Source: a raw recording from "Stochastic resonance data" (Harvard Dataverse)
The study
The authors use perforated-patch current clamp with calcium imaging on isolated rabbit sinoatrial node (heart pacemaker) cells, injecting sine-wave or noise currents of different amplitudes to examine the role of stochastic resonance.

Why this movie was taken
It is one of forty noise recordings, not chosen for what it shows; some may be repeat trials on one cell. No current is injected at 0-10 s (frames 1-250, its own baseline); 25 pA white noise is injected through the pipette at 10-20 s (frames 251-500). This timing is assumed from the protocol. No drug is listed. Top: calcium indicator fluorescence (dye not recorded), grey, fixed contrast. Bottom: same field as smoothed dF/F, black 0 to white 1.17, relative values only; F is each pixel's slowly varying 25th percentile. Movement or focus shifts also show there. Each 40 ms frame averages 8 camera frames (200 per second, inferred), binned 2x2, so faster events are blurred. Pixel size unknown; voltage not shown. The stack may have been filtered in time. Straight horizontal steps or fine grids are probably camera artefacts. Other cells or debris may be in view.

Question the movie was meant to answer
Does the cell's calcium activity differ between the period without injected current and the period with noise, and if so how?

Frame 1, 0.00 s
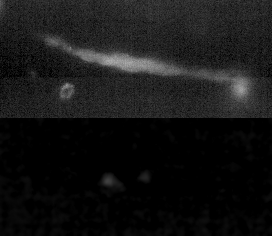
The spindle-shaped cell is an isolated rabbit sinoatrial node myocyte, thickest in its middle and tapering into long thin ends. From other work, such cells pace the heart by coupling two oscillators. Sarcoplasmic reticulum, refilled by SERCA, releases calcium through ryanodine receptors as small local events. Some of that calcium leaves through the sodium-calcium exchanger, whose inward current, together with HCN and calcium channel currents, helps depolarise the membrane. When an action potential fires, L-type calcium channels open and trigger release along the whole cell. If the coupling is weak, local releases can continue without producing a beat. The experiment asks whether noise current, by jittering the membrane potential, can help such subthreshold activity reach threshold.

No current is being injected yet, and the cell is between whole-cell transients or not firing at all; one frame cannot say which. Its stores are probably releasing calcium locally: dF/F rises modestly at two separate sites in the thick central part, one larger and stronger, while the tapered ends stay at baseline. These look like local calcium releases rather than an action-potential transient, which should light the full length almost together. The bright round body at one tip and the small ring nearby show no dF/F signal, so they are probably debris or other cells.

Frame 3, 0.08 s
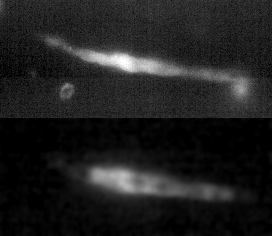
The cell fires what looks like a spontaneous beat, with no current injected. Local release comes first: by 0.04 s the stronger central site has grown into a bright patch across the cell's width, the weaker site has changed little, a small spot has appeared between them, and the tapered ends are still at baseline. By 0.08 s calcium is up along most of the cell, including far down the taper leading to the round body. Calcium waves in heart cells typically travel about 0.1 mm/s, only a few micrometres per frame, so the jump more likely reflects an action potential opening L-type channels and triggering release everywhere.

This order fits the early release driving exchanger current that helped reach threshold, but without voltage the cause is unproven. The early patch remains brightest, while the opposite thin end barely responds, perhaps because it holds less releasable calcium or lags. The earlier local releases therefore now look like the run-up to a beat.

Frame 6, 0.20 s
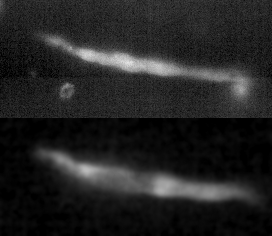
The beat completes its upstroke and is already relaxing. By 0.12 s calcium is high from tip to tip, including the thin end that barely responded at 0.08 s. That end was therefore lagging rather than short of releasable calcium. This near-synchronous rise strengthens the case for action-potential-triggered release, although voltage is not shown.

The signal starts to fall by 0.16 s and has dropped markedly along the whole cell by 0.20 s. SERCA is probably pumping calcium back into the stores while the sodium-calcium exchanger extrudes some, and release has ended or nearly so.

The central region that released first is now dimmer in dF/F than the flanking segments, which stay brightest. Its ryanodine receptors probably opened early and its local store was partly emptied before the beat, so its recovery began sooner. Its higher resting fluorescence could also make its dF/F look smaller.

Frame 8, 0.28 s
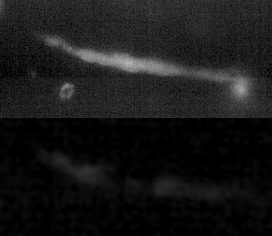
The cell is clearing the beat's calcium almost completely and entering diastole. dF/F roughly halves by 0.24 s and falls by more than half again by 0.28 s, leaving only a faint residue. Both tapered ends decline alongside the middle, so clearance acts along the whole cell rather than as a retreating wave. SERCA probably does most of this, refilling the stores while the sodium-calcium exchanger removes the rest.

The central, early-releasing region is at or close to its reference level while the flanking segments still hold some calcium. If higher resting fluorescence alone had dimmed the centre, it should have kept pace with the flanks in proportion. Its further drop therefore favours earlier recovery, although a small movement as the cell relaxes could also lower dF/F there.

No new local release is visible. The ryanodine receptors are probably still refractory and the stores refilling, so the next run-up has not visibly begun.

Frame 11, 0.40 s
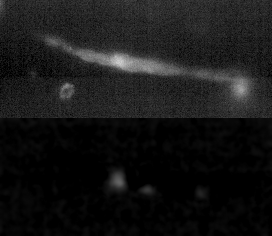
The cell finishes clearing the beat and then restarts local calcium release in diastole. By 0.32 s its whole length is close to reference, with only a trace left toward the free thin end. At 0.36 s a faint patch appears in the thick centre, and by 0.40 s it is a strong release reaching across much of the cell's width. A weaker, separate site has joined it nearby. Both lie in the region that recovered first, so its stores have probably refilled and its ryanodine receptors become available again soonest.

A third, small spot in the taper toward the round body is faint at 0.36 s and slightly stronger at 0.40 s. Several sites therefore seem to be releasing independently, rather than one wave spreading.

The pattern resembles the run-up to the first beat, about 0.4 s earlier, a plausible cycle for rabbit pacemaker cells. These releases are probably feeding exchanger current again, but the rest of the cell is still quiet and no second beat is visible yet.

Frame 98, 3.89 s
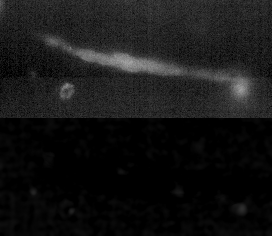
The cell is beating spontaneously, still with no injected current, and the state of the tissue has changed little: a complete cycle takes about 0.4 s, close to the opening interval. After a quiet phase at 3.49 s, local releases appear by 3.53 s in the thick centre and in the taper toward the round body, and by 3.61 s calcium is high along the whole cell. It falls over the next 0.16 s and is back near reference by 3.85 s.

The centre again dims before its flanks, which strengthens the idea that release and recovery there run early. The release patch is broader and slightly shifted compared with 0.40 s, so clusters of ryanodine receptors probably fire partly at random, within a region that repeatedly leads.

At 3.89 s only traces hardly above background remain, so the next run-up is not yet clear. This regular firing suggests that the baseline oscillators are already well coupled, leaving noise few silent beats to rescue.

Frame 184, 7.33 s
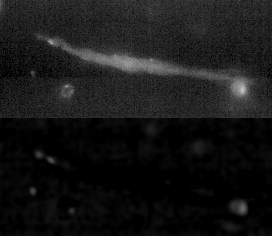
The cell is still pacing itself without injected current, and its cycle remains about 0.4 s, so the baseline oscillator is steady. After a quiet phase at 6.93 s, small clustered releases appear in the thick centre at 6.97 s. By 7.05 s they have become a strong central release with only a weak rise along the tapers, and by 7.09 s calcium is high from end to end. The local phase thus again leads into a beat, probably with exchanger current helping reach threshold. Calcium then falls after 7.13 s and is nearly cleared by 7.29 s.

The narrow zone where release began is already dim at 7.09 s, while both flanks stay high. This ties early recovery to early release more closely, although local store depletion remains an inference.

The persistent signal at the free thin end is probably not calcium release: it outlasts the beat, and the round body and a nearby speck have brightened and sharpened too, suggesting a focus shift. At 7.33 s no new run-up is clear.

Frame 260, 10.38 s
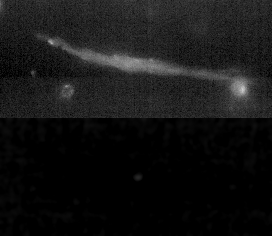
The cell fires what is probably its first beat under noise, assuming injection began at 10 s, and it follows the same sequence as before. It is quiet at 10.02 s; by 10.06 s three separate local releases appear in the thick centre. By 10.10 s calcium is high across a broad, sharply bounded part of that centre and only faint along the tapers, and by 10.14 s it is high from end to end. It is cleared by about 10.34 s.

The beat arrives 0.36 s after the previous one, slightly sooner than the usual 0.37–0.40 s. The preceding cycle, completed just before injection was due, was equally short, so the quickening began without the current and noise need not explain it. A cell already firing regularly may have little room to gain.

The segment that lights first is the one that dims first, and the bright flanks begin close to its edges. This match strengthens the link between early release and early recovery.

At 10.38 s a single small, weak spot in the centre may be the next run-up. The round body and thin end no longer stand out in dF/F, supporting a focus shift, to which the reference may since have adapted.

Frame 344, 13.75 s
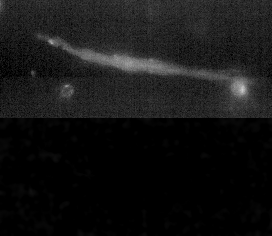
The cell is still beating after about 3.7 s of presumed noise, and its cycle remains about 0.4 s, so this sample shows no clear change in the pacemaker rhythm. One cycle cannot reveal subtler effects on beat-to-beat timing. The cell is quiet at 13.39 s; by 13.47 s separate local releases appear in the thick centre, one compact and one split in two. By 13.51 s release is patchy across the centre and reaches into the taper toward the round body, and by 13.55 s the whole cell is high. Calcium is clearly falling by 13.63 s and has cleared by 13.75 s.

At 13.55 s two dimmer zones lie where the early sites were, while the strip between them, silent at 13.47 s, stays bright. This site-by-site match favours early release, and probably local store depletion or refractory ryanodine receptors, over higher resting fluorescence or movement as the cause of early dimming.

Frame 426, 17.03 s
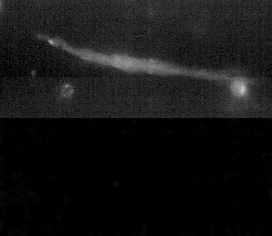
The cell is still beating after about 7 s of presumed noise and keeps the same order of release, but its cycle has begun to lengthen. The beat sampled here comes 0.42 s after the previous one, and the cycle before it was about 0.43 s. No cycle in the period without current exceeded about 0.405 s. The change is a few percent, and noise, slow rundown or light exposure could each cause it.

Two small sites in the thick centre release calcium at 16.63 s, grow into separate patches by 16.67 s and spread across the centre by 16.71 s. Calcium is high along most of the cell at 16.75 s, but both tips catch up only at 16.79 s, so the beat's release probably develops later there. SERCA and the sodium-calcium exchanger then probably clear the calcium, which is near reference by 16.99 s.

The centre again dims first, and its darkest zone at 16.79 s lies around one of the two early patches. The other patch had grown nearly as strong by 16.71 s yet dims less. The same zone was also the dimmest in several earlier beats, including the first, when it did not lead. Early release therefore probably explains part of the dimming, and a lasting local difference, such as a smaller store or fewer ryanodine receptors, the rest.

A tiny central spot at 17.03 s, barely above background, may begin the next run-up.

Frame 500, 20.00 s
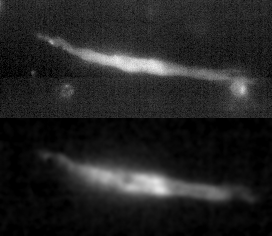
The cell reaches the presumed end of the noise still beating, with one unusually drawn-out beat on the way. At 17.39 s a single central site releases calcium. The release grows and spreads stepwise along the centre for about 0.15 s, and the first site has already faded by 17.56 s, as the tapers rise. The signal peaks only at 17.64 s, at the lowest whole-cell height in the recording. The spread is slow enough for calcium-induced release passing between receptor clusters. The early release probably took longer to bring the membrane to threshold, while part of the store was already spent or refractory. The beat still followed, about 0.42 s after the previous one.

The last beats return to the usual pattern. Calcium is high from tip to tip at 19.60 s, clears first in the centre and is near reference by 19.84 s. At 19.96 s several separate patches release in the thick centre, with a faint spot in the taper toward the round body. By 20.00 s calcium is up along most of the cell, though the tips lag. A small notch between the early patches lies about where a bright strip separated two dimmer zones in the previous beat, so the leading sites and the late strip probably keep similar positions.

From about 15 s cycles average 0.41 s, against 0.39 s without current. Noise may contribute, but in other isolated rabbit pacemaker cells exposure to the excitation light lengthens and unsettles the cycle, on average after about 20 s and as early as 12 s (PMC3695077). The slowing therefore cannot be assigned to the current.

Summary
This isolated sinoatrial node cell paces itself. In diastole, ryanodine receptors release calcium locally, usually in the thick centre, then calcium rises along the whole cell, usually within roughly 0.1 s. That is too fast for a propagating wave and probably reflects an action potential opening L-type channels. Exchanger current from the early releases probably helps reach threshold, as in other rabbit pacemaker cells (PMC3695077), but voltage is not shown. SERCA and the sodium-calcium exchanger then probably clear the calcium within about 0.2 s.

The cell completes 51 transients without a missed beat, and the last frame catches another rising. One beat, at 17.39–17.76 s, is unusual: local release spreads stepwise for about 0.15 s before the tapers follow, and the whole-cell peak is the lowest of the recording. From roughly 4.2 to 6.5 s dF/F is distorted, and the round body and nearby ring look different afterwards. This fits a focus shift better than a change in calcium handling.

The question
The movie answers partly: noise causes no abrupt or large change in calcium activity. There are 26 beats in each half, counting the last one rising, with mean cycles of 0.386 s without current and 0.394 s with presumed noise. Local central release leads whole-cell release in both periods (0.00–0.12 s and 6.97–7.09 s versus 13.47–13.55 s and 16.63–16.79 s). Its lead, about 0.07–0.08 s, and the peak heights after the focus shift do not clearly differ between periods.

Timing does become looser. The standard deviation of the cycle rises from 0.012 to 0.021 s, mostly through drift: cycles are near 0.37 s at 10–12.5 s and 0.41 s after 15 s. Seven of the last 12 exceed every cycle seen without current. This later slowing could come from noise, rundown or light. In other rabbit cells, excitation light lengthens the cycle and makes it more variable, on average after about 20 s and as early as 12 s, and a cycle variation near 5% is normal (PMC3695077); here it is about 3% before noise and 5% during it.

A cell already firing regularly leaves noise few silent beats to rescue. By contrast, a companion recording with the same listed current (576) shows no visible beat for 10 s, then beats from about 0.5 s after noise begins and continues after it stops. One cell, without voltage or a time-matched control, cannot exclude subtle effects.

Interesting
1. Sites that release first tend to dim first (7.05–7.09 s, 13.47–13.55 s). Between beats, whichever part of the centre leads becomes relatively dimmer, so the link is not only a matter of position. Yet one zone of the centre, toward the round body, is the dimmest in about nine of ten beats even when another site leads. Local stores may be depleted, or receptors refractory, on top of a fixed local difference. I am fairly confident of the match, less of the mechanism. Imaging store calcium with a low-affinity dye, alongside faster cytosolic imaging, could separate these.

2. The central region starts nearly every beat, while the tips often lag and a late strip sometimes separates the leading sites. Ryanodine receptor clusters may be denser at the leading sites, or the strip could be a nucleus or a receptor-poor zone. The repeated lead is fairly certain; its cause is a guess. Mapping release sites over every beat, then staining receptors and nuclei in the same cell, would test it.

3. The slow beat near 17.5 s may show a local release that spread before the membrane reached threshold. It occurs once, so noise or chance could explain it. Aligning calcium with voltage and the injected current at 200 frames per second, with equally long recordings without current, would test both this beat and the late slowing.

